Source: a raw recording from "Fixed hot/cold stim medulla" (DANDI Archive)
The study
The authors image neuronal calcium in live larval zebrafish by two-photon microscopy while the water flowing past is warmed and cooled, to ask how neurons of the medulla represent hot and cold stimuli.

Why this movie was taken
It is one of many recordings; hindbrain planes were imaged one after another, each during its own run of the same temperature sequence. This is plane index 4 of fish 71 (6 days post fertilisation, nac -/-; Elavl3-H2B:GCaMP6s), aimed at the medulla; neighbouring regions may be included. Each small spot is a neuronal nucleus, brighter when its neuron is active. One grey panel, 0-1068 s, 171 frames, each a 6.3 s average of 15 raw frames, so faster events are blurred. Pixels 0.893 µm (field about 400 µm). Light smoothing, fixed contrast, no motion or bleaching correction; speckle is photon noise, focus may drift, and the picture may be rotated or mirrored. Approximate water temperature: 25.6 °C at start; cooling to 22.5 (47-91 s); back to 25.6; warming to 29.8 (147-178 s) and about 32.8 (208-246 s); cooling to 21.9 (328-448 s), then 20.5; warming to 24.8 (522-560 s) and 30.2 (635-666 s), then 31.3; cooling to 26.9 (747-830 s) and 20.7 (875-983 s); warming to 27.8 (983-1025 s).

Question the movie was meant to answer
Does nuclear fluorescence in this plane change with water temperature, and if so where and when?

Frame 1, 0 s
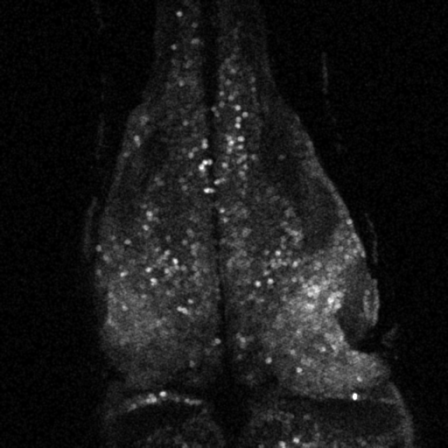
The hindbrain of a living larva lies in this optical section, its two halves separated by the dark midline. The medulla narrows toward the spinal cord at one end; at the other, the densely packed, bright lateral tissue is probably cerebellum, with what looks like the edge of the optic tectum beyond it. The two sides do not match, so the plane probably cuts the brain at a slight tilt. GCaMP6s fused to histone H2B sits in neuronal nuclei, which leaves the axon- and dendrite-rich neuropil as dark lateral patches.

In larval zebrafish, temperature reaches the brain through sensory neurons, including those of the trigeminal ganglion, and hindbrain circuits turn it into signals for heating, cooling or absolute temperature that can guide swimming. Firing lets calcium into the neuron and on into its nucleus, where this slow indicator reports it over seconds. The coming cooling and warming will test which nuclei follow temperature, and in which direction.

At 25.6 °C, before any change, scattered medullary nuclei are already bright, some clustered beside the midline and others in loose groups on both sides. These neurons may be spontaneously active or may simply express more indicator; one frame cannot separate the two.

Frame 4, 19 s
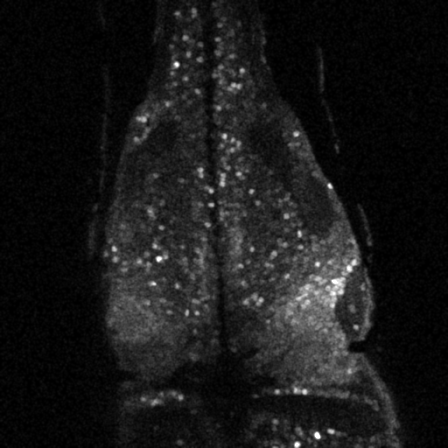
The water is still at 25.6 °C, so nothing here can be a response to temperature. The plane is settling through the tissue and sampling different neurons: the brain's outline and the neuropil borders change together, and the spinal end of the medulla now shows many more nuclei on both sides of the midline. Neuronal firing would not reshape anatomy, so most nuclei that appear or vanish have probably entered or left the focal plane.

The shift is largest in the first 6 s and slows after that. By 13-19 s many nuclei can be matched, including a small group near the midline and a bright cluster at the lateral edge of the probable cerebellum. A nucleus at that tissue's rostral-lateral corner is bright at 13 s and much dimmer at 19 s; it may have fired briefly, but residual drift could do the same. The first frame is therefore a poor baseline for single neurons; the frames just before cooling should serve better.

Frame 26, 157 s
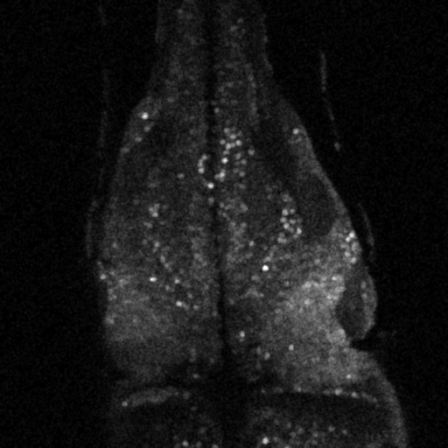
The larva probably moves before any thermal stimulus: at 31 s, still at 25.6 °C, dense spinal-end and caudolateral nuclei come into view for one frame and the rows beside the neuropil break up. The plane shifted and mostly came back by 38 s, so such events need no temperature trigger.

Cooling then appears to recruit neurons on both sides of the rostral medulla and, on one side, in the probable cerebellum. Many nuclei beside the neuropil brighten between 44 and 63 s and stay bright to 88 s, about 1.5 times their earlier level, while the surrounding anatomy holds largely steady. Cold-sensitive input could drive this, but so could swimming triggered by cooling; one trial cannot separate them.

At about 107 s, during rewarming, the plane steps to another depth. The cold-recruited rows thin out, while a caudal midline group and a compact lateral cluster beside the neuropil stand out. Their arrival with the step means that different neurons probably came into focus, so I cannot read it as a rewarming response. Within this steadier view the lateral cluster dims by 157 s, and early warming has no widespread response yet.

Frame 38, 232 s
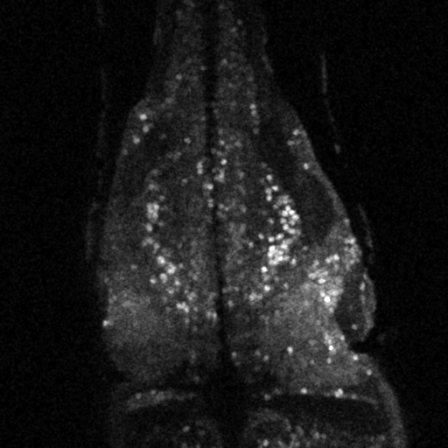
Warming now recruits a coherent population: bilateral bands of rostral medullary neurons running from the medial edge of the lateral neuropil toward the rostral midline. They appear within one frame at 163 s, at about 27.8 °C; nuclei in band positions are nearly twice as bright as at 157 s. So sudden a rise on a gradual ramp suggests a threshold, or a swim or arousal event. The plane also steps slightly at 163 s, so some cells may have come into focus. By 182 s, however, the anatomy outside the bands closely resembles 157 s and the bands remain bright, which makes real firing likely; GFP-based indicators generally dim when warmed.

Many cells stay bright on the 29.8 °C plateau (182-207 s), longer than slow indicator decay alone would readily explain, suggesting a signal of warmth level rather than only heating rate. During the second ramp one band gains only about a tenth and the other does not change, so the response looks close to saturated by 30 °C.

On one side, probable cerebellar neurons join clearly only at 220-232 s, perhaps needing greater heat or reflecting heat-evoked swimming, which could also drive the bands. The caudal midline group fades as warming continues, although small focus changes accompany its decline.

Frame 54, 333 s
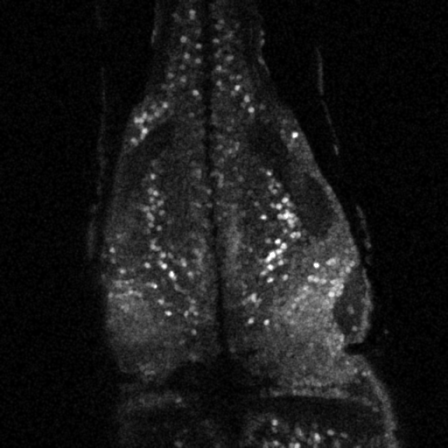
The warmth-responsive bands in the rostral medulla keep firing as the water peaks at 32.8 °C and then rests between about 31.6 and 32 °C. At 245 s nuclei throughout the plane are smeared along the body axis, so the larva probably struggled or swam near the hottest point. Both bands are bright again as sharp nuclei at 251 s and stay so to about 320 s, longer than slow indicator decay can explain, so this strengthens the case for a sustained signal of warmth level. They are weaker by 333 s, which could be mild adaptation or a focus change; cooling began only about 5 s earlier, so it tests little yet.

The probable cerebellar neurons behave differently: many dim by 264-283 s, after the movement and as the water eases to 31.6 °C, then a bright lateral group returns at 302-314 s near 32 °C. A simple high-temperature threshold fits this poorly; intermittent swimming or arousal could drive them.

Paired rows of nuclei at the spinal end appear at 283 s, fade, and return at 333 s. Between 251 and 320 s the plane flickers repeatedly between slightly different depths, so focus probably contributes to those rows, although episodic motor-related firing remains possible.

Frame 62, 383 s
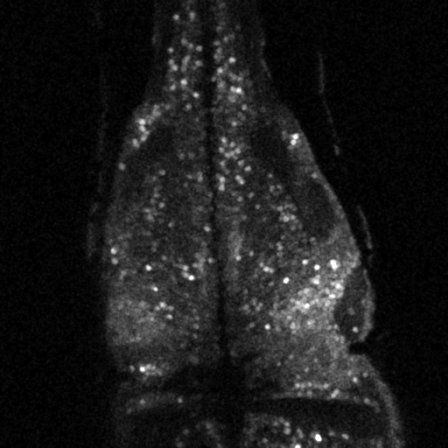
The warmth-responsive bands in the rostral medulla disengage as the water cools, while a different population becomes active. Between 333 and 358 s, with the view changing only slowly, band nuclei lose about a quarter of their brightness as the water falls below 30 °C, a fading that cooling of a GFP-based indicator would generally oppose. This supports a warmth-level signal. At 364 s rows light up again, but the plane steps into that frame and again out of it, so the rebound is probably displacement, perhaps during a movement. By 377-383 s, at roughly 28 °C, the bands are much fainter, with dim nuclei still in much the same places.

By 377-383 s, neurons beside the caudal midline, mainly on one side, and at the spinal end brighten, as do many probable cerebellar neurons on that side. A compact cluster between cerebellum and tectum, barely visible at 333 s, also lights up on the other side. Cooling or release from warmth-driven inhibition could recruit them, as could swimming. The water is still warmer than at the start, so these cells do not require cold. The focus steps make the caudal midline and spinal-end groups the least certain.

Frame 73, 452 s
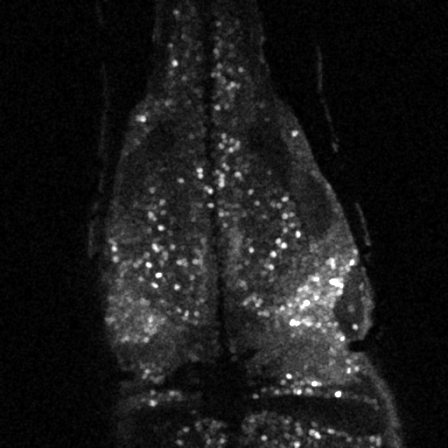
As the water passes below its starting temperature, a cold-recruited population emerges in the rostral medulla, in much the same territory as the faded warmth bands. Scattered nuclei on both sides, along the medial edge of the neuropil and nearer the cerebellum, are faint at 383-396 s. They stand out by 427 s, at roughly 24 °C if the ramp is linear, and stay bright at 440-452 s. Bilateral recruitment in a second cooling strengthens the cold-sensitive reading of the first. The ramp has barely ended, so cold level and cooling rate remain inseparable, and I cannot tell whether any of these cells also belong to the warmth bands.

Probable cerebellar neurons on one side strengthen steadily through the ramp, as they did in the first cooling, so a cold-related drive is now more likely there; cold-evoked motor activity could also supply it. The compact cluster between cerebellum and tectum stays bright to 427 s and fades by 452 s.

Caudal midline neurons stay active, joined by others across the midline from 408 s. The spinal-end neurons are bright to about 408-415 s and much dimmer by 452 s, so they do not simply follow cold. Tectal-edge nuclei also change, so some drift may contribute, though matched medullary nuclei make drift unlikely to explain the cold recruitment.

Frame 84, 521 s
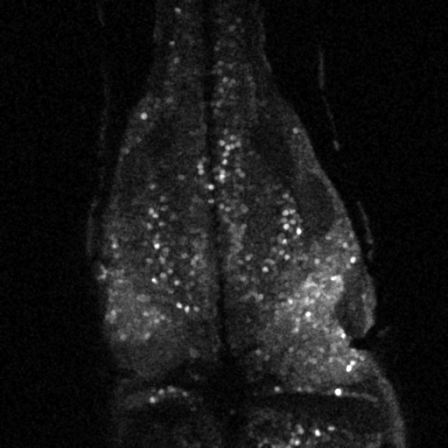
Cold-recruited neurons in the rostral medulla remain active after the main cooling ramp, favouring a signal of cold level over cooling rate alone. Bright nuclei persist on both sides through 509 s, about 60 s past the ramp's end, longer than slow GCaMP6s decay alone would readily explain. The water still settles from 21.9 toward 20.5 °C, so slow residual cooling could help sustain them. Individual cells fluctuate: a row beside the neuropil weakens at 465-496 s and is bright again at 509 s.

Spinal-end neurons return at 465-496 s, strongest near 477 s, then fade. Their recurrence in both warmth and cold fits episodic motor or arousal activity better than temperature coding, though drift may contribute. Probable cerebellar neurons stay active to about 496 s and begin dimming by 509 s.

At 521 s the plane has shifted: the tectal edge, the pocket beside the cerebellum and many nuclei change together. Warming has not begun, so the sharper cerebellar loss and tighter caudal midline cluster cannot be read as temperature responses.

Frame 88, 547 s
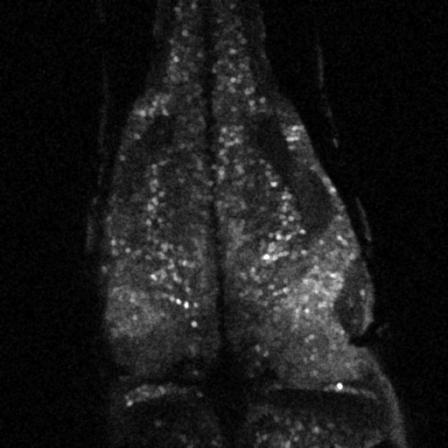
Rewarming begins with a quieting of the medulla, then an abrupt, movement-like event overtakes it. From 528 to 540 s, as water climbs from about 20.5 toward 22.5 °C, rostral medullary nuclei on both sides dim gradually while many stay recognisable in place. Withdrawal of cold drive is possible, with slow calcium and indicator decay shaping the decline. However, the shift at 521 s had already changed which neurons are in view, so I cannot show that these are the cells recruited by cold. Caudal midline neurons also dim, and individual probable cerebellar nuclei had mostly faded by 528 s.

By 547 s, within one 6 s average, bright nuclei line the neuropil, the cerebellar border, the caudolateral edges and the spinal end. At about 23.3 °C the water is still below its starting temperature, so a warmth-level signal cannot readily explain this. Heating-rate input is possible, but the suddenness and spinal-end involvement favour swimming or arousal. Laterally smeared nuclei suggest the larva moved, and altered tectal nuclei show a focus shift. Many of the newly visible cells may therefore have entered the plane rather than fired.

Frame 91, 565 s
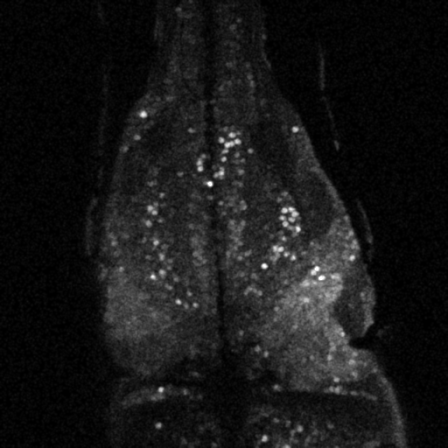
The abrupt event at 547 s collapses within one frame, leaving a smaller set of medullary neurons active as rewarming ends. Spinal-end and caudolateral nuclei are largely gone by 553 s, faster than nuclear GCaMP6s usually decays, and the smearing has cleared. A brief movement-related focus shift therefore probably contributed more to that event than I allowed, though swimming may have caused it.

At 553 s rows beside the neuropil are bright on both sides. On one side many occupy the positions of the warmth-band nuclei of 188-238 s and are nearly as bright, although the water is only about 24 °C. That band can therefore light up without warmth, probably with movement or arousal, and it thins out by 559-565 s. On the other side a compact cluster remains bright as the water reaches about 24.8 °C.

The cluster and the prominent caudal midline group repeat the arrangement seen at 113-150 s, so they are probably the same cells. The plane has also returned to about that depth, so their reappearance need not be a response to rewarming. Three probable cerebellar nuclei brighten abruptly at 565 s without a widespread response there, suggesting sparse firing.

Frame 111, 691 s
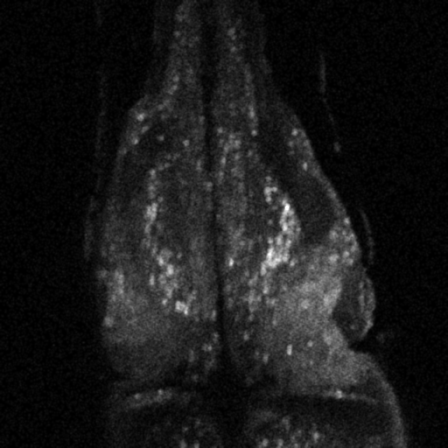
Heating re-engages the warmth-responsive medullary neurons, and a movement episode follows. While the water stays near 25 °C, the compact lateral cluster and the caudal midline neurons remain active in a steady plane, dimming only gradually to 628 s. A cluster bright for over a minute after rewarming ended cannot simply report heating rate; ongoing activity, a moderate-temperature signal or high indicator expression remain possible. Single probable cerebellar nuclei brighten and fade independently.

The familiar bands beside the neuropil appear within one frame at 647 s, at about 27.5 °C, fall back at 653 s, and return from 660 to 685 s near 30 °C. The repeat occurs at almost the same temperature as the first onset and in much the same nuclei, which supports warmth-driven recruitment. The plane again steps slightly at onset, however, so focus or a brief movement may explain its abruptness. The caudal midline group weakens a little, as in the first warming.

At 691 s, nuclei are smeared along the body axis, as at 245 s. The larva probably struggled or swam. No dense spinal-end group appears this time, unlike at 547 s, so the event did not bring in the same tissue. Smear makes the brightness of the bands unreliable in this frame.

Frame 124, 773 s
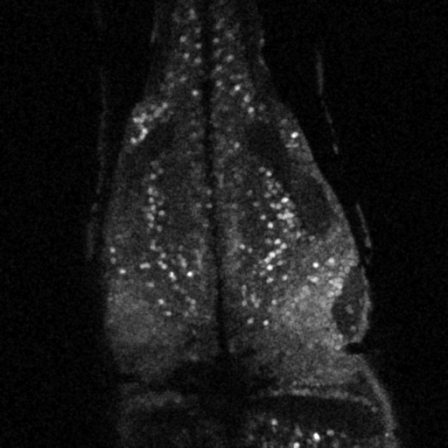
The warmth-responsive medullary neurons hold their activity through the hot plateau, then begin to weaken as cooling sets in. Once the movement smear clears, individual nuclei beside the neuropil are bright on both sides at 704 s and stay so through 748 s near 31.3 °C, so the strong bands at 691 s were not just a product of motion. This third sustained warm response again favours a warmth-level signal. Probable cerebellar neurons differ: lateral groups bright at 704 s fade by 716 s while others take over, despite steady heat, as motor or arousal activity might produce.

The bands are still strong at 760 s, but sparser and dimmer by 773 s, at about 30 °C. That temperature sustained them during the first warming, so absolute warmth alone does not explain the drop; sensitivity to cooling could. Paired spinal-end nuclei and a caudolateral cluster become prominent, resembling the earlier cooling from heat. However, the tectal edge, the pocket beside the cerebellum and the rostral midline change too, so a focus shift probably contributes to both the loss and the recruitment.

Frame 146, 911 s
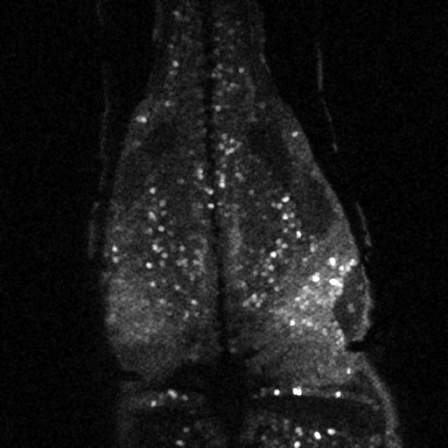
Cooling from heat repeats the earlier hand-over: the warmth-responsive bands disengage while caudal midline neurons engage. The bands are weak on both sides by 798-817 s, at roughly 28 °C, with many dim nuclei still in place, so some of the drop at 773 s was probably real rather than focal drift. They briefly recover at 842 s on the 26.9 °C plateau, but the brain has shifted too, so movement or arousal may explain it.

Midline neurons appear by 798-817 s and persist through the plateau, so ongoing cooling is not required; release from warmth-driven inhibition remains possible.

By 911 s, at about 24.8 °C, sparse nuclei brighten beside the neuropil on both sides, resembling the earlier cold recruitment, while spinal-end and caudolateral neurons fade. That repeated spinal-end sequence weakens my purely episodic reading, although new tectal-edge nuclei suggest drift may contribute. Probable cerebellar neurons strengthen on one side from 817 s, through steady and falling temperature alike.

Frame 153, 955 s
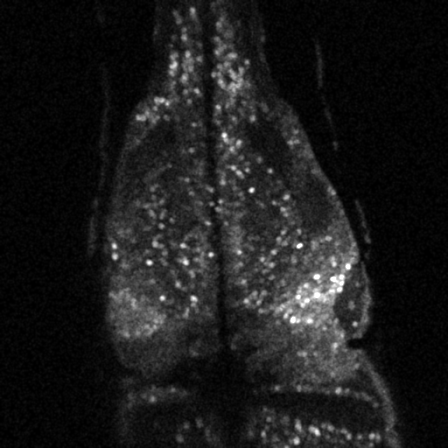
Cold-recruited medullary neurons stay active as the water cools from about 24.6 toward 22.5 °C, until an abrupt shift interrupts the view. Through 949 s, largely the same nuclei remain bright beside the neuropil on both sides, in fairly stable anatomy that closely resembles the first cooling. This third cooling with bilateral recruitment supports cold-driven input, though during a continuous ramp cold level and cooling rate remain inseparable. The caudal midline cluster also persists, while a few neurons at the caudal medullary edge brighten individually by 942 s.

At 955 s, within one frame, dense spinal-end and caudolateral nuclei appear while the row beside the neuropil breaks up. Bright tectal-edge nuclei vanish and others appear at the same time, so the plane has probably shifted, perhaps because the larva swam or struggled; the cold-recruited cells need not have fallen silent. Nearly the same spinal-end arrangement came into view at 31 s, when the water was steady at 25.6 °C. The event therefore needs no thermal cause and probably brings the same tissue into focus, although some spinal-end neurons may also have fired. The event at 547 s during warming looked less alike, but it too argues against a simple cooling or heating trigger.

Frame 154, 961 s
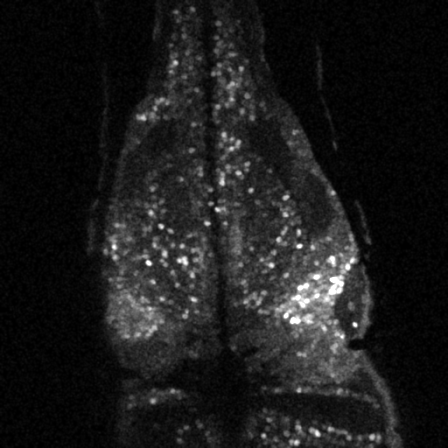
The cold-recruited medullary neurons were still active through the abrupt shift. At about 22 °C, with cooling still under way, bright nuclei again line the neuropil on both sides, and more stand out toward the rostral midline. Their return within one 6 s frame fits the plane moving back toward its earlier depth, and supports the suspicion that they had not fallen silent at 955 s.

The dense spinal-end clusters dim and break up into scattered nuclei over the same step. Nuclear GCaMP6s usually decays more slowly, so these cells were probably displaced from focus at least in part, as after 547 s, though a brief swim-related burst could have added to their brightness. The caudolateral group on one side persists, and the caudal midline cluster remains active with some different nuclei prominent, so the refocusing is probably incomplete.

Probable cerebellar neurons on one side brighten further near the lateral edge. Motor activity or arousal could drive them, but so soon after a shift, focus cannot be excluded.

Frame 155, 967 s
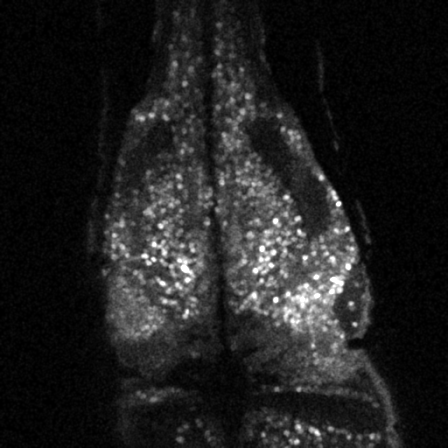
A second abrupt event sweeps the rostral medulla while the water is still cooling, at about 21.6 °C. Within one 6 s frame, dense groups of neurons brighten on both sides, from the medial edge of the neuropil toward the rostral midline, and a few at the lateral edge join. Gradual cooling cannot readily explain such a sudden change. Streaked nuclei on one side suggest that the larva moved, so a swim or struggle, with its motor and arousal signals, is a plausible driver.

Part of the gain is probably refocusing: the neuropil border changes shape, and distinct caudal midline nuclei give way to a more diffuse field. However, many tectal nuclei keep their places, so a uniform plane shift is unlikely to explain everything. Spinal-end neurons dim, unlike at 547 and 955 s.

The pattern occupies much of the warmth-band territory. That territory can therefore light up in the cold, although I cannot tell whether the same cells are involved.

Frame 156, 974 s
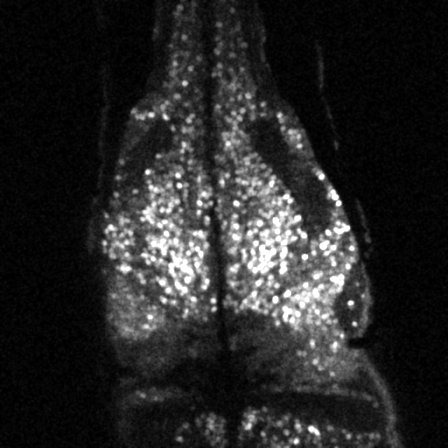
The rostral medullary event at 967 s has grown into the broadest synchronous activation of the recording, at about 21.2 °C and still cooling. Neurons on both sides now shine from the neuropil border almost to the midline, and compact groups at both lateral edges join. Many nuclei already bright at 967 s are brighter, and the neuropil, lateral edge and most tectal nuclei keep their places, so much of the gain is probably real firing. A further rise over 6 s suits nuclear GCaMP6s, which lags the firing that drives it. A struggle or arousal burst, perhaps provoked by cold, fits better than a graded temperature code.

The activity is also reaching the midbrain: paired groups of small nuclei flanking the midline at the medial edge of the tectum have begun to brighten. They may belong to the torus longitudinalis, which lies attached to the medial tectum [PMC7082427].

Nuclei streaked or diffuse at 967 s are now sharp and round, so the larva has probably stilled; motion blur may have understated the earlier brightness. Spinal-end neurons show only a small rise, and on one side only a couple of probable cerebellar nuclei brighten, so the recruitment is regionally selective.

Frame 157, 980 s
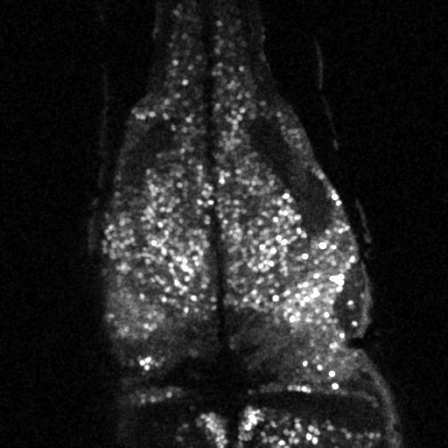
The burst moves forward through the brain: medullary neurons begin to dim at about 20.9 °C while midbrain neurons reach their peak. Paired groups flanking the midline at the medial tectum more than double in brightness within 6 s, and a compact cluster between cerebellum and tectum, silent at 974 s, lights up on one side, in the place of the one active at 377-427 s. Neighbouring tectal nuclei keep their places and the overall anatomy is close to that at 974 s, so a focus shift is unlikely to explain this. A delayed wave of arousal or movement-related input to the midbrain could; cold alone would not be so sudden.

In the medulla, neurons dim modestly on both sides, and the compact groups at the lateral edges keep their arrangement as they fade, so the decline is probably real. A partial drop over 6 s is compatible with nuclear GCaMP6s decay after a brief burst. Because the water is still near its coldest, it supports a transient struggle or arousal signal over a graded cold code.

Probable cerebellar neurons on one side remain bright while the medulla dims, so the two regions are not simply falling together; spinal-end neurons again show no surge.

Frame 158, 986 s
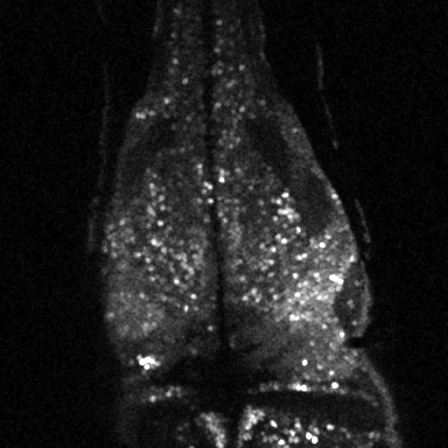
The burst keeps draining from the rostral medulla, exposing the sparser neurons that were active beneath it, but it lingers in the midbrain. Across both sides, the many moderately bright nuclei between neuropil and midline fade into a dim background. A compact group beside the neuropil on one side, a looser row opposite and small clusters flanking the caudal midline stay bright in matching positions. Such selective loss suggests that a transient struggle or arousal signal is ending, with calcium and indicator decay setting the pace, while sustained input or high expression holds the remaining cells.

The paired medial tectal groups remain bright and only slightly weaker, and the compact cluster between cerebellum and tectum brightens further. These regions therefore follow the medulla by one or two frames, as a spreading arousal or movement-related signal might. The midline and tectal outlines largely hold, making focus a lesser factor, although spinal-end dimming leaves some shift possible.

Warming began only about 3 s ago and has raised the water to roughly 21.2 °C, so this is too early to call a rewarming response. Probable cerebellar neurons on one side stay bright but are dimming.

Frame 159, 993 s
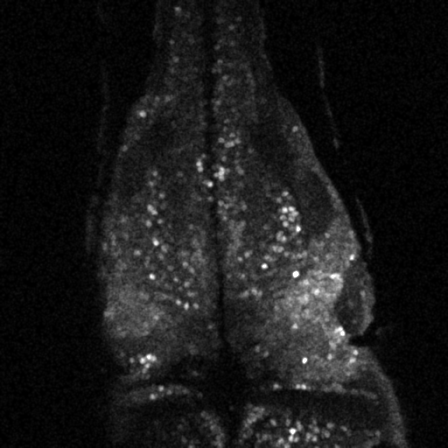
The burst is ending everywhere, at about 22.4 °C, but the plane also jumps, so this frame cannot show what early rewarming does. The pocket beside the cerebellum is reshaped, tectal nuclei change and spinal-end nuclei disappear together, much as they did when rewarming began at 521 s. Nuclei thin out on both sides of the rostral medulla, most clearly toward the cerebellum. The jump, the tail of the 967-974 s burst and withdrawal of cold drive could all contribute.

Probable cerebellar nuclei on one side dissolve into a diffuse glow within 6 s, so their loss probably owes much to focus and cannot be read as silencing. The medial tectal groups and the compact cluster between cerebellum and tectum also fade sharply, through decay, refocusing or both.

A compact cluster beside the neuropil on one side and the caudal midline neurons are bright in the arrangement they held through 565-628 s. They are probably the same cells, seen again because the plane has returned to that depth. My reading of the whole residual set as cold-recruited was therefore too broad; some cells may be persistently active or simply rich in indicator.

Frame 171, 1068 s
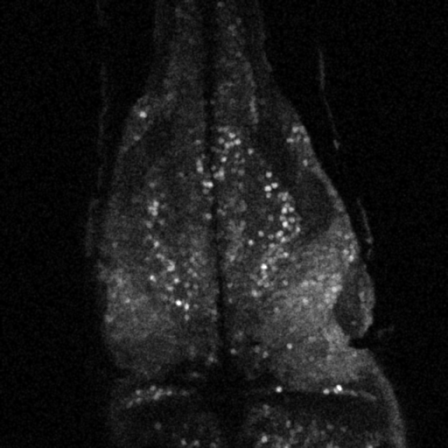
The final warming carries the rostral medulla from quiet into a weak and unsteady version of its warm state. Neurons on both sides are sparse at 1005-1018 s, as cold drive and the earlier burst subside. By 1030-1043 s, with the water near 27.8 °C, nuclei in the positions of the warmth bands brighten by about a third on one side and less on the other. On the first side many dim again at 1055 s and return by 1068 s in steady water, so arousal or small focus shifts also modulate them. A response graded with warmth could explain the weakness, but at 163 s similar water gave a much stronger response; time, state or focus must therefore also matter.

Caudal midline neurons are prominent from 1005 s and persist, in the same arrangement and at about the same depth as after the previous rewarming, so their return need not reflect temperature. The compact lateral cluster stays bright throughout, supporting persistent activity or high expression. Probable cerebellar tissue remains mostly diffuse, showing no clear warm response.

Overall, medullary fluorescence does change with temperature: repeated warming and cooling recruit neurons bilaterally beside the neuropil, while movement, internal state and a focus that shifts along with the temperature cycle limit single-cell conclusions.

